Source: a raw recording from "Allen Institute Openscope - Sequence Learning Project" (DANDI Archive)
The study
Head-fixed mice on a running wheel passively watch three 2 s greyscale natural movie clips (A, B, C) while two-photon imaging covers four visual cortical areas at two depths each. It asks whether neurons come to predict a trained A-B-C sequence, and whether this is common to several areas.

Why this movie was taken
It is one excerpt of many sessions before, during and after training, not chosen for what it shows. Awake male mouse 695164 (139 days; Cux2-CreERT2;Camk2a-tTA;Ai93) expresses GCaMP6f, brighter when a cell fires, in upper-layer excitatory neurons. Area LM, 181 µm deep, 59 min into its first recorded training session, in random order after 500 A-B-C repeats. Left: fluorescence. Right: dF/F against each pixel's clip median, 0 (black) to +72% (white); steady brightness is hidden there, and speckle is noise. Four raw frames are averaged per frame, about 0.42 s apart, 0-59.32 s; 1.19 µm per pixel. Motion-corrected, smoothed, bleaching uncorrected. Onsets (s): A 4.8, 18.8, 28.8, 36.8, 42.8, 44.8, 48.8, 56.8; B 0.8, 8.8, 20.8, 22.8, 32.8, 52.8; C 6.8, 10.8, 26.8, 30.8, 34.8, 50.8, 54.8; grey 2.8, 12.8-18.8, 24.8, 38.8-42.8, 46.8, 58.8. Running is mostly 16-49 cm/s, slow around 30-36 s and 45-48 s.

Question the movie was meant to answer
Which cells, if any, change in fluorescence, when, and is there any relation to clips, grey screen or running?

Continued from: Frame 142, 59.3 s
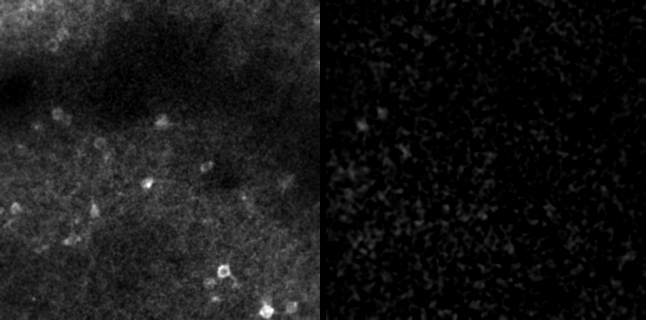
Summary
Upper-layer excitatory neurons in LM fire sparsely. Spikes admit calcium, which brightens GCaMP6f until it is cleared, usually within about a second. Most somata stayed near baseline while a few burst at recurring moments within clips. During A, a neuron beyond the vessel shadow fired 1.0-1.5 s in (5.9, 19.8, 37.9, 43.8, 50.1, 58.1 s), often with radiating dendrites; a shadow-margin neuron followed near A's end (6.7, 20.6, 30.7, 38.7, 44.6, 46.7, 50.9, 58.9 s). At B's onset, a shadow-border neuron fired (0.8, 8.8, 21.0, 53.0 s; weakly 23.1 s), and as B ended an edge cell fired (0.8, 2.9, 10.9, 22.7, 24.8, 34.9, 54.7 s). During C, an elongated neuron rose 0.3-0.6 s in (7.2, 11.4, 27.3, 51.3, 55.1 s; faintly 31.1, 35.3 s), then a small soma 0.9-1.4 s in (8.0, 11.8, 27.8, 35.8, 51.7, 56.0 s). Grey was mostly quiet, though two cells fired at 16.4 s.

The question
The movie answers much of it. Clip-timed firing is clear: late A in eight of eight A clips, mid-A in six of eight, B's onset in five of six, late B in seven of seven, the small C cell in six of seven; the elongated cell rose in all seven C clips but barely in two. Shuffling the clip labels rarely gave such regular timing (p at most 0.003 for each). Grey drives no clearly established response; late-A and late-B signals outlast their clips. Running alone recruits no obvious cell. However, the mid-A, small C and B-onset cells failed in the slowest presentations of their clips, and the elongated and late-B cells were weakest in theirs, while late A was spared. This suggests cell-specific gain or reliability, confounded with clip order and based on few slow trials. In other mice LM holds cells tuned positively and negatively to speed, and running makes single-neuron responses more reliable across visual areas (PMC8967903). Responses followed varied predecessors, so learned prediction is not needed. In a recording of apparently the same field three days earlier, before any training, the elongated cell already fired early in C, the edge cell late in B, and mid-A and late-A cells weakly or less often, so their tuning did not come from the trained order.

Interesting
First, cells divide clips into successive moments: mid then late A (50.1-50.9 s), onset and end of B (53.0-54.7 s), early then later C (27.3-27.8 s). Such brief, precisely timed episodes are known for natural movies in mouse V1 (PMC8397750). I am confident of the order, not the cause. Shuffling, reversing or cutting clip segments would separate visual features from local circuitry.

Second, slow running and immediate replay spared the late-A cell (46.7 s) but not the mid-A cell (45.9-46.3 s). The mid-A cell also failed in a non-repeated A as running slowed (28.8-30.7 s), which favours behavioural state over adaptation. Yet the elongated cell, weak here when slow, fired well in the earlier recording with the mouse stationary. Confidence is low; many repeats at controlled intervals, matched for running speed, would test it.

Third, dendrites brighten visibly with some bursts and lose their signal before the soma (27.3-27.8, 46.7-47.1 s). Back-propagating spikes are the probable cause; in mouse layer 2/3 cells they open voltage-gated calcium channels in some branches and not others (PMC8979587). Weaker signal also disappears sooner. Confidence is moderate; faster, multi-plane imaging of sparsely labelled cells with electrical recording would test this.

